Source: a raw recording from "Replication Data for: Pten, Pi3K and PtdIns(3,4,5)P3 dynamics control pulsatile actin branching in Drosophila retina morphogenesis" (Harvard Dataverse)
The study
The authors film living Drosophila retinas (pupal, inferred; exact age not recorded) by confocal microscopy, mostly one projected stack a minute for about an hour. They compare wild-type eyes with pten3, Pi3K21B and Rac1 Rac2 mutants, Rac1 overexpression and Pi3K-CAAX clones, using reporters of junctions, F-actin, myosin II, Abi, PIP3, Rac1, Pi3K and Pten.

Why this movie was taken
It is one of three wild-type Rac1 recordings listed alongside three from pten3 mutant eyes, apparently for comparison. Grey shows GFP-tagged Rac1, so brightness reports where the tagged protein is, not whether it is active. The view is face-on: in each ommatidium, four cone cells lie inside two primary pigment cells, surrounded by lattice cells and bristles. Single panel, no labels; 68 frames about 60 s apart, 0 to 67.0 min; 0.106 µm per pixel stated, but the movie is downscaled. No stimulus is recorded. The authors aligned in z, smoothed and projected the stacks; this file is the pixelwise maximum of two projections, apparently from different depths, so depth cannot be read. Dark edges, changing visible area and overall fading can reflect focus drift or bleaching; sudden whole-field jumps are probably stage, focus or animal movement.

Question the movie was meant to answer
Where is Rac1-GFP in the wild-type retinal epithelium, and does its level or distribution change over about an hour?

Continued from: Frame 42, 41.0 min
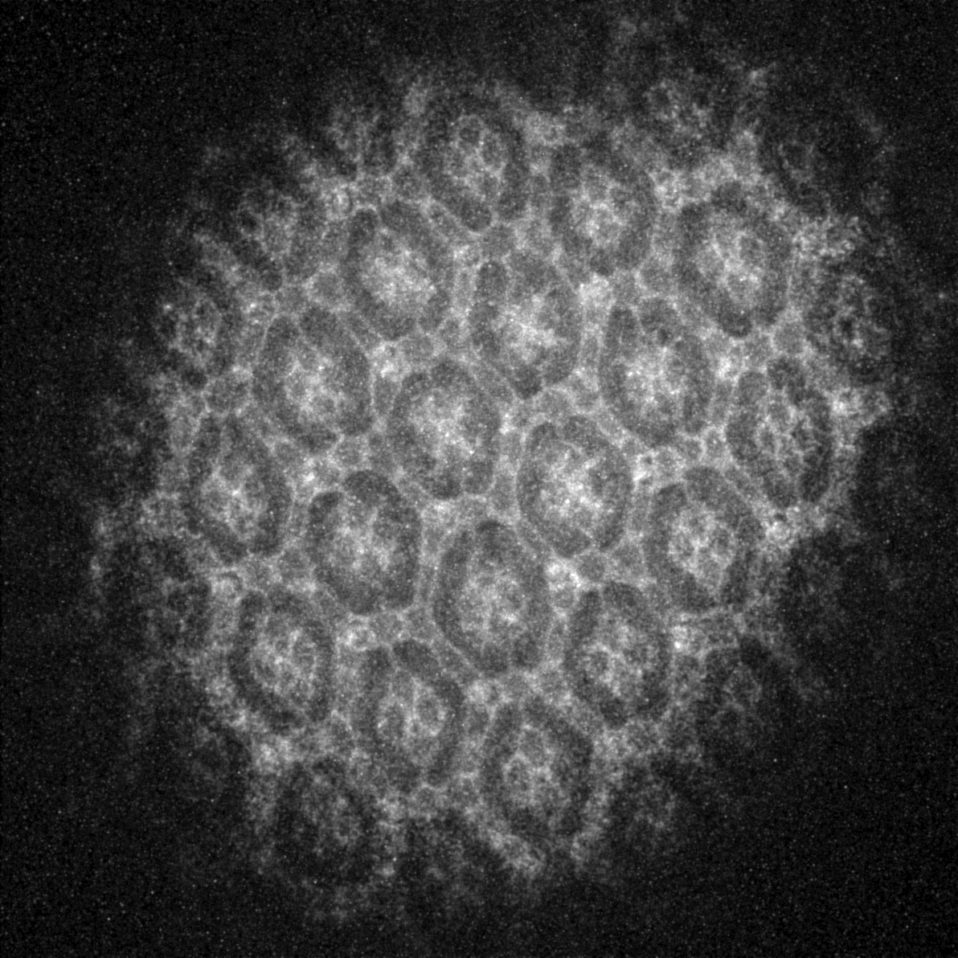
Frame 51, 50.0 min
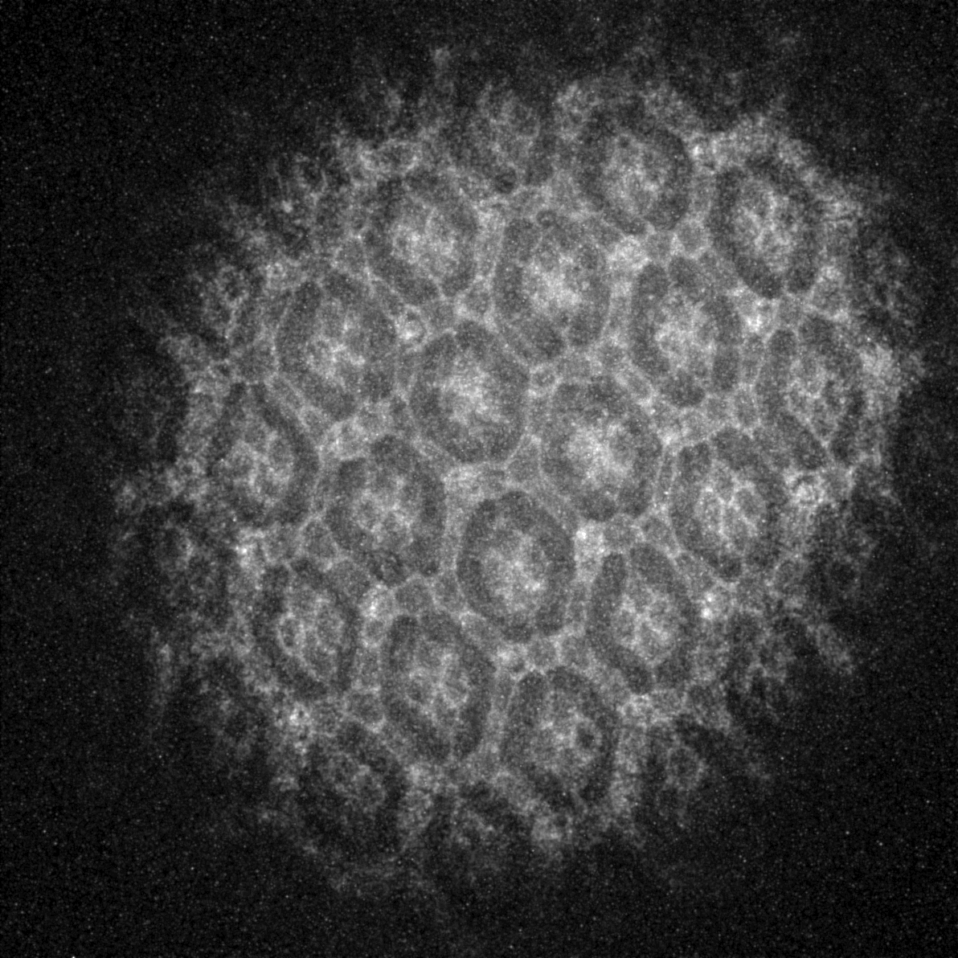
The retina keeps sliding as one sheet, with no further cell loss that I can detect. Ommatidia move together by nearly a third of their length over nine minutes, slowly until about 44 min and faster towards the end, yet the spacing between central units hardly changes and the lattice cells I can follow keep their neighbours. Because the slide speeds up again and passes the position held before the last jump, recoil no longer explains all of it; continuing drift of the pupa or stage fits better.

At the closed lattice corner, the Rac1 spot weakens further relative to its surroundings, while the cells on either side meet there.

Ommatidia on the leading side dim, while several trailing ones become clearer. Crispness of the cone-cell contacts still depends on where a quartet lies on the dome, and so on the height sampled, rather than on Rac1 recruitment.

Rac1-GFP keeps its ranking: low in primary pigment cells, higher in lattice cells, cone cells and presumed bristle groups. At least two of these groups show an outer Rac1-rich ring, a dark gap and a bright core for several minutes, as nested socket and shaft cells would.

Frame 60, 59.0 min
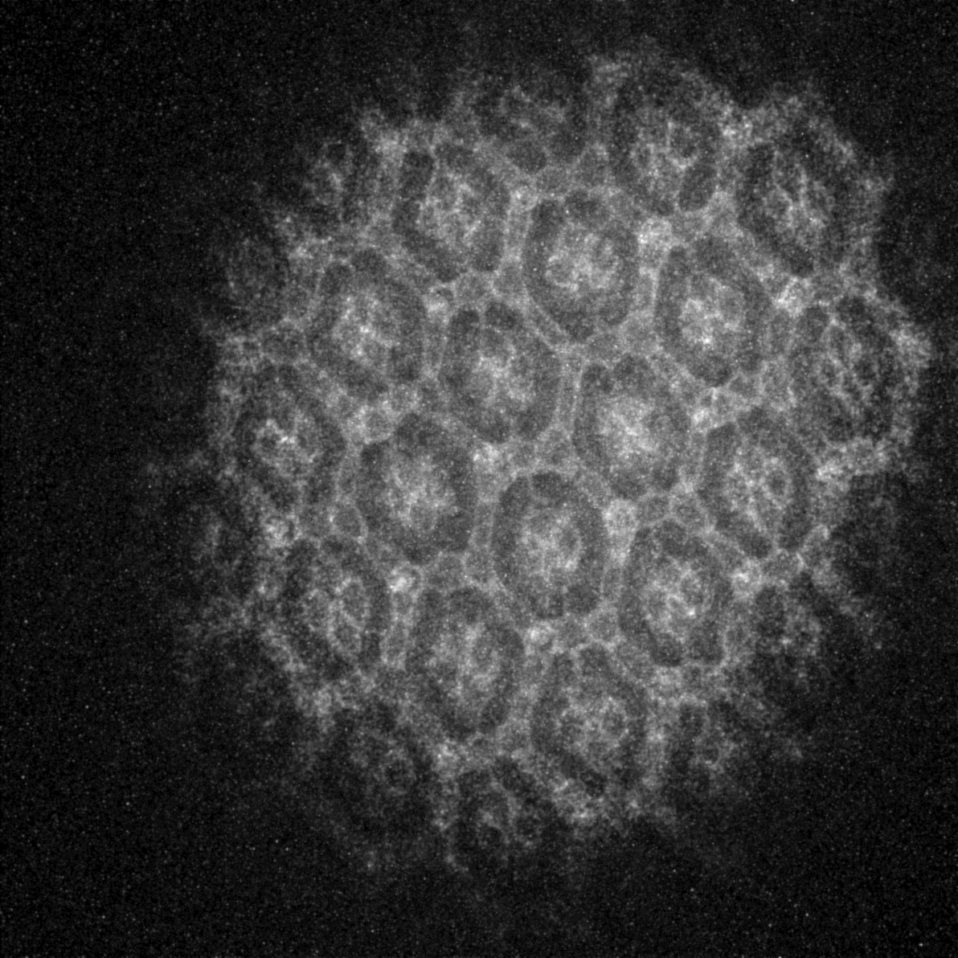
The retina completes the repair of its lost-cell corner while it slides as one sheet. The Rac1-GFP spot there lasts until about 55 min and fades towards the level of ordinary lattice corners by 58 min. The small cell and the edge cell that flanked the lost cell now share a plain contact, so this part of the lattice has gained new neighbours. If the Rac1 pool was used to seal the gap, it disperses once the cells meet; that link is a guess.

Ommatidia move together by about a quarter of their length over nine minutes, fairly steadily and without another jump, and the other neighbours I can follow stay the same.

Cone cells near the leading margin show Rac1-rich outlines most clearly at 53 to 54 min, then dim and blur as they move outward. On the trailing side, one quartet gains a bright central contact by 59 min. These opposite changes fit movement across the dome better than a shared Rac1 response. At least two presumed bristle groups keep their outer ring and bright core when neighbouring minutes are combined.

Primary pigment cells remain low in Rac1-GFP. Central ommatidia fade further, in proportion across cell types.

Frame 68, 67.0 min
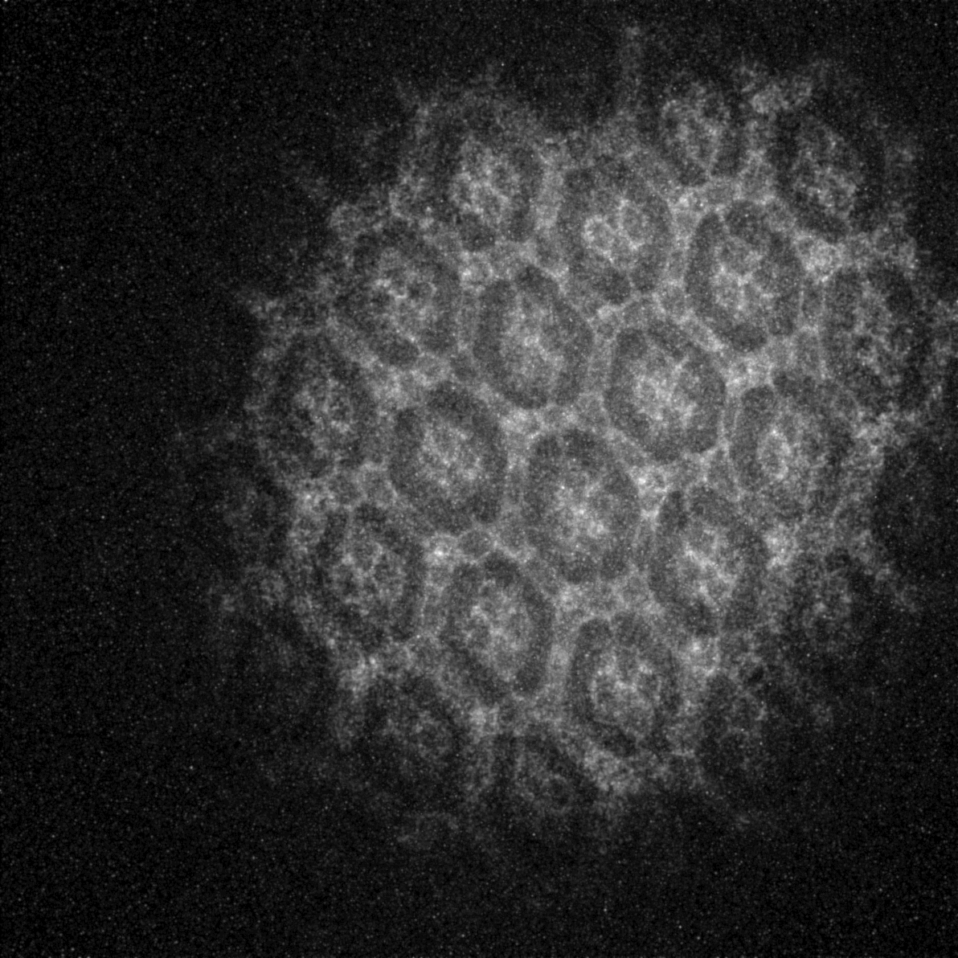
The retina ends the hour with one small cell fewer at the surface of its central lattice. Its former neighbours stay joined, and the Rac1-GFP patch that marked the closure is no longer distinguishable from ordinary contacts. Ommatidia slide together by about a third of their length over eight minutes, without another jump, and the other lattice cells I can follow keep their neighbours.

Cone quartets near the leading margin go from a bright, diffuse glow to crisp Rac1-rich outlines around darker interiors. Outer ommatidia on both leading and trailing sides dim, and central ones fade by about a tenth, so movement across the dome alone does not suffice; a focus change, with bleaching, probably adds to it. Two presumed bristle groups still show a ring around a bright core, so minute-to-minute flicker of such rings mostly reflects noise and depth.

Over the hour, Rac1-GFP stays low in primary pigment cells and higher in cone cells, lattice cells and presumed bristle groups, with no sustained tissue-wide redistribution. The clear local change was the transient patch where a cell closed. Whether that Rac1 was active, or drove the closure, needs an activity or effector reporter.

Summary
The retinal epithelium is a lattice of ommatidia: four cone cells inside two primary pigment cells, framed by lattice cells and bristle groups. In other work, active Rac1 recruits SCAR/WAVE and drives branched actin, which can expand cell contacts against myosin II contraction. Here the cells keep a standing, uneven Rac1-GFP pool. It outlines lattice cells over a diffuse interior signal, is high in cone cells and presumed bristle groups, and is low in primary pigment cells, from 0 to 67 min.

The lattice is not entirely static. One small cell at a central corner constricts from about 8 min, loses about 60% of its apical outline by 18 min and closes at about 20 min. A Rac1-rich patch fills the site, is brightest at about 22 to 37 min, and is gone by 64 min, when the flanking cells share a plain contact. This is probably removal of a surplus cell, as known from other work (PMC1950886). The other lattice cells I could follow keep their neighbours.

The sheet drifts as a unit and jumps at 19 and 32 min. The second jump reverses the first and is followed by recoil, so a pupal twitch or stage slip is likely. Cone contacts look crisper toward the margins, which fits a domed eye crossing the sampled depths.

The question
The movie answers this partly. It is clear about location between cell types: primary pigment cells stay at about 0.6 of the cone-cell signal and 0.7 of the surrounding lattice signal throughout. It is less clear within cells, because the projection merges depths and cannot separate membrane seen face-on from cytosol.

The distribution changes locally once, at the closing cell, where Rac1-GFP reaches about 1.8 times its surroundings and then disperses. I see no sustained tissue-wide redistribution. Absolute level is unresolved: the signal in central ommatidia falls by about half over the hour, but in proportion across cell types, and two other wild-type recordings also fade. Bleaching and focus probably explain most of it, and a real uniform loss is not excluded. Rac1 activity is not tested.

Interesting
1. A cell leaves the surface and Rac1 gathers where it closes. Neighbours may seal the gap with Rac1-driven protrusions, as in cultured epithelia (PMC7810754), or the closing cell's own crowded membrane may be bright. I am confident of the closure and patch, not of death, of the cell's identity or of whose Rac1 it is. The site lies where the pattern predicts a bristle group, so it may be an incomplete one. Combine a junction marker and caspase sensor with single-cell Rac1 clones and separate z-slices.

2. Primary pigment cells carry little Rac1-GFP beside bright neighbours. They may hold less Rac1, or simply have less membrane in the sampled depth. The contrast is certain, its cause is not. Compare with endogenous Rac1 staining and with a membrane marker and free GFP imaged at the same depth.

3. Some presumed bristle groups resolve into an outer Rac1-rich ring, a dark gap and a bright core, most clearly after about 36 min. These may be socket cells around shafts. I am fairly sure of the structure and unsure of its identity. Label socket and shaft cells, and keep the separate z-slices.

4. Cone quartets show crisp contacts or a diffuse glow depending on their place on the dome. Rac1 may be junctional at one height only; this is a guess. Image full stacks with a junction marker and measure Rac1 at each height.

